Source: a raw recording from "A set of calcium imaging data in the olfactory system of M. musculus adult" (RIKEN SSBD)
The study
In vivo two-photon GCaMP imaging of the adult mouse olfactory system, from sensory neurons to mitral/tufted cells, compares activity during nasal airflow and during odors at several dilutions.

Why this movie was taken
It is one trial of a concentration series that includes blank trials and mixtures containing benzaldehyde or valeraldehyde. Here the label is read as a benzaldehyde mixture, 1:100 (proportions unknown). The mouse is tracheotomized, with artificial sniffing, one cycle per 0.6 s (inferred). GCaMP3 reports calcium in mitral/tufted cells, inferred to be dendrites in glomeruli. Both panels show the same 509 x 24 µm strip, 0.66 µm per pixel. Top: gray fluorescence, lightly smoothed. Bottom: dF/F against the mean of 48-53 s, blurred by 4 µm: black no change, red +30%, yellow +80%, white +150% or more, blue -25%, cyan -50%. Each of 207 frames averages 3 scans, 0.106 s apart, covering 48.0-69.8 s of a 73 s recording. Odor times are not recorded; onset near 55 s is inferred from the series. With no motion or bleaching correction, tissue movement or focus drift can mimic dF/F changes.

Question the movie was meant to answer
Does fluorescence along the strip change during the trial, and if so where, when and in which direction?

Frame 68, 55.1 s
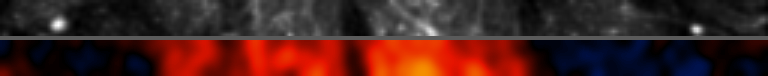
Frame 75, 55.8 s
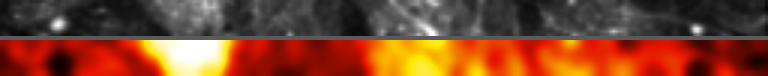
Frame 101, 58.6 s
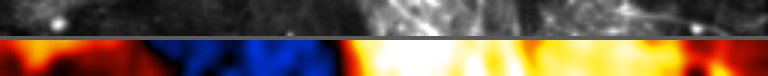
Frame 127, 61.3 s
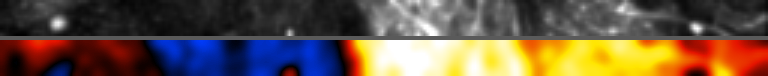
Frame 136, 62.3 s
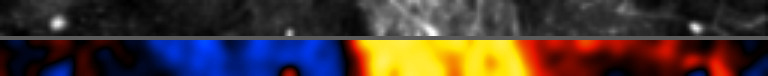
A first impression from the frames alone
Two odor-excited glomeruli become suppressed within their own borders and lose the sniff rhythm for the rest of the movie. Seen: the wedge is excited to about +150% by 55.6 s, reaches baseline near 58.2 s, then stays 14-20% below its mean. Its neighbor is below its mean by 56.3 s. The suppressed area at 58.6-61.7 s keeps the slanted edge of the area excited at 55.4-56.0 s. Pre-odor swings of several percent shrink to 1-2%, while the adjacent fiber-crossed glomerulus still pulses. Inference: the same terminals that carried the excitation have probably gone silent, through depolarization block or adaptation, and no longer relay airflow. Spreading inhibition should not respect the excited outline so closely. Output calcium alone cannot exclude strong local feedback inhibition in those glomeruli.

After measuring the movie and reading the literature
Strong odor silences glomeruli's airflow rhythm afterwards
In one mouse, two spots in the brain's smell center that were excited by an odor then fell below their resting level and stopped pulsing with each artificial sniff, for seconds, in all four odor trials examined and not in the one blank trial, while most neighboring spots kept pulsing.

The decisive tests cannot be run on these movies: sensory terminals were not imaged and inhibition was not blocked. What follows establishes the observation and ranks causes.

Before odor, mitral/tufted tufts pulse once per artificial sniff. In the benzaldehyde-mixture 1:100 movie two glomeruli are excited, sink below rest and stop pulsing. The wedge peaks near 55.8 s, crosses baseline at 58.3 s and ends at -21%; its neighbor peaks at 55.4 s, crosses at 56.3 s and ends at -18%. Rhythm falls from 3.3% and 6.2% of mean brightness to 0.4%, while the fiber-crossed and far-right regions keep theirs. Raw gray agrees. Frame averaging, drift and bleaching would not be so selective. The observation is confirmed.

It repeats in 4 of 4 odor trials for the wedge and 4 of 4 for the neighbor, where one is brief and recovers by 68.8 s. A third glomerulus joins in 1 of 4. The fiber-crossed, leftmost and far-right regions never do, and none of seven regions does in the single blank. That blank is not event-free: two other glomeruli respond near 55.5-57 s.

The interpretation is partly supported. Of nine silenced glomerulus-trials, four go quiet during odor, all at 1:100, as depolarization block would predict; one does so late in the odor, and four only around or after its presumed end. With valeraldehyde 1:2700 both glomeruli pulse vigorously first. Block alone is therefore insufficient. The matching outline is not evidence against inhibition, since inhibition of a glomerulus's own tufts would have the same outline. Inhibition from imaged neighbors fits badly: in one trial the neighbor falls before the fiber-crossed glomerulus rises. Dim indicator is not the full account: at equal brightness the wedge shows 4.4% rhythm in one trial and 0.6-0.9% in two others, although this rests on one window and cannot be tested at the deepest drops.

I favor quiet or adapted sensory input (about 55%), by analogy with print: suppressed tufts usually lose glutamate input and glomerular habituation is peripheral. Inhibition within the glomerulus or output-cell after-hyperpolarization remains at about 27%, and one study places adaptation in the bulb. Against my reading, the fiber-crossed glomerulus is driven hard and keeps pulsing, the neighbor is silenced after smaller peaks, and normal sensory neurons sustain firing in slices.

The nearest paper opened, PMC8059884, reports adapting and suppressive responses with concentration. Left as possibly new is loss of the resting sniff rhythm after odor. The likely source paper could not be read and may show it. One mouse, one strip and one trial per condition limit the claim.

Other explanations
1. Inhibition within the same glomerulus, or after-hyperpolarization of mitral/tufted cells (about 27%). For: tuft calcium cannot separate this from lost input, the outline would match equally, and PMC8474650 places adaptation in the bulb. Against: must last about 8 s after odor with almost no pulsing; printed glutamate data favor lost input. Not excluded.
2. Depolarization block of sensory neurons (about 10% as sole cause). For: 4 of 9 silences begin during odor, all at 1:100. Against: 4 of 9 begin around or after offset; in Val 1:2700 both glomeruli pulse at about 9-14% through the odor first. It could start the silence at 1:100.
3. Inhibition from neighboring active glomeruli (about 5%). Against: in Val 1:100 the neighbor already falls at 55.5 s with fiber-crossed at -0.15, rising from 55.9 s; silence persists with fiber-crossed back at 0.00; in Val 1:2700 the neighbor pulses with the wedge at about +1.1. Unimaged glomeruli cannot be excluded.
4. Indicator too insensitive at low calcium (about 2% as full account). Same glomerulus at equal brightness: wedge 4.4% at F -0.08 (Bz 1:2700, 60.1 s, one window, odor still on) against 0.6-0.9% at F -0.08 to -0.10 (both 1:100 trials); neighbor in Val 1:2700 0.4% at -0.08 going down and 2.5% at -0.09 coming back; 'right' 2.0-5.5% in Bz 1:100 against 0.5-1.1% in Val 1:100, at F -0.08 to -0.14. Not testable at F -0.20 to -0.26, and equal mean F could hide mixed tufts.
5. Drift, focus, bleaching or lost airflow (about 1%): ongoing rhythm in neighbors, blank trial.

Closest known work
Nearest: PMC8059884 (passages opened): glutamate onto mitral/tufted dendrites; higher concentration often turns sniff-locked responses into strongly adapting ones; 3.5% of pairs biphasic; suppression accompanied by glutamate below baseline. Same: concentration-dependent adaptation and suppression under 2 Hz inhalation. Left as new here: loss of the rhythm at rest after odor; their suppression window ends 0.5 s after odor.
PMC4585128 (passages opened): 30 s odor reduces later odor responses for minutes, peripherally. Differs: odor responses tested, not airflow rhythm.
PMC7198493 (passages opened): silencing of OMP-knockout sensory neurons by odor and mechanical puffs; Het controls sustain firing. Differs: knockout, sensory neurons.
PMC11908152 (passages opened): non-monotonic concentration responses in mitral/tufted glomeruli, explained by inhibition and stated not to be rapid adaptation.
PMC8474650 (passages opened): output adapts more than input, supporting the bulbar rival; off-activity then suppression in 2/500.
PMC13116878 (passages opened): resting glomerular activity depends on airflow and sensory firing.
PMC7378796, PMC6597857 (passages opened): sniff-locking and inhalation-linked suppression.

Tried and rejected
Focus, drift and bleaching; indicator floor, tested across glomeruli (silenced 0.3-1.1%, others 3.6-6.2%) and within the same glomerulus; lateral inhibition by timing; depolarization block as sole cause; peak size as predictor (failed). The outline argument was dropped: non-diagnostic and weaker in the neighbor.
Awkward measurements: the blank is not free of events (fiber-crossed +0.51 at 55.7 s, 'right' +0.39 near 57 s), so valve, pressure or trace odor acts there too, though the wedge and neighbor do not respond; in Val 1:2700 the neighbor patches are 0/16 silenced over 63.5-69.5 s because it recovers; Bz 1:2700 wedge patches 7/8; the blank neighbor declines 3.4% -> 2.3%. My first color decoding had a false plateau near +0.3, corrected in a check. Last search refused for quota.

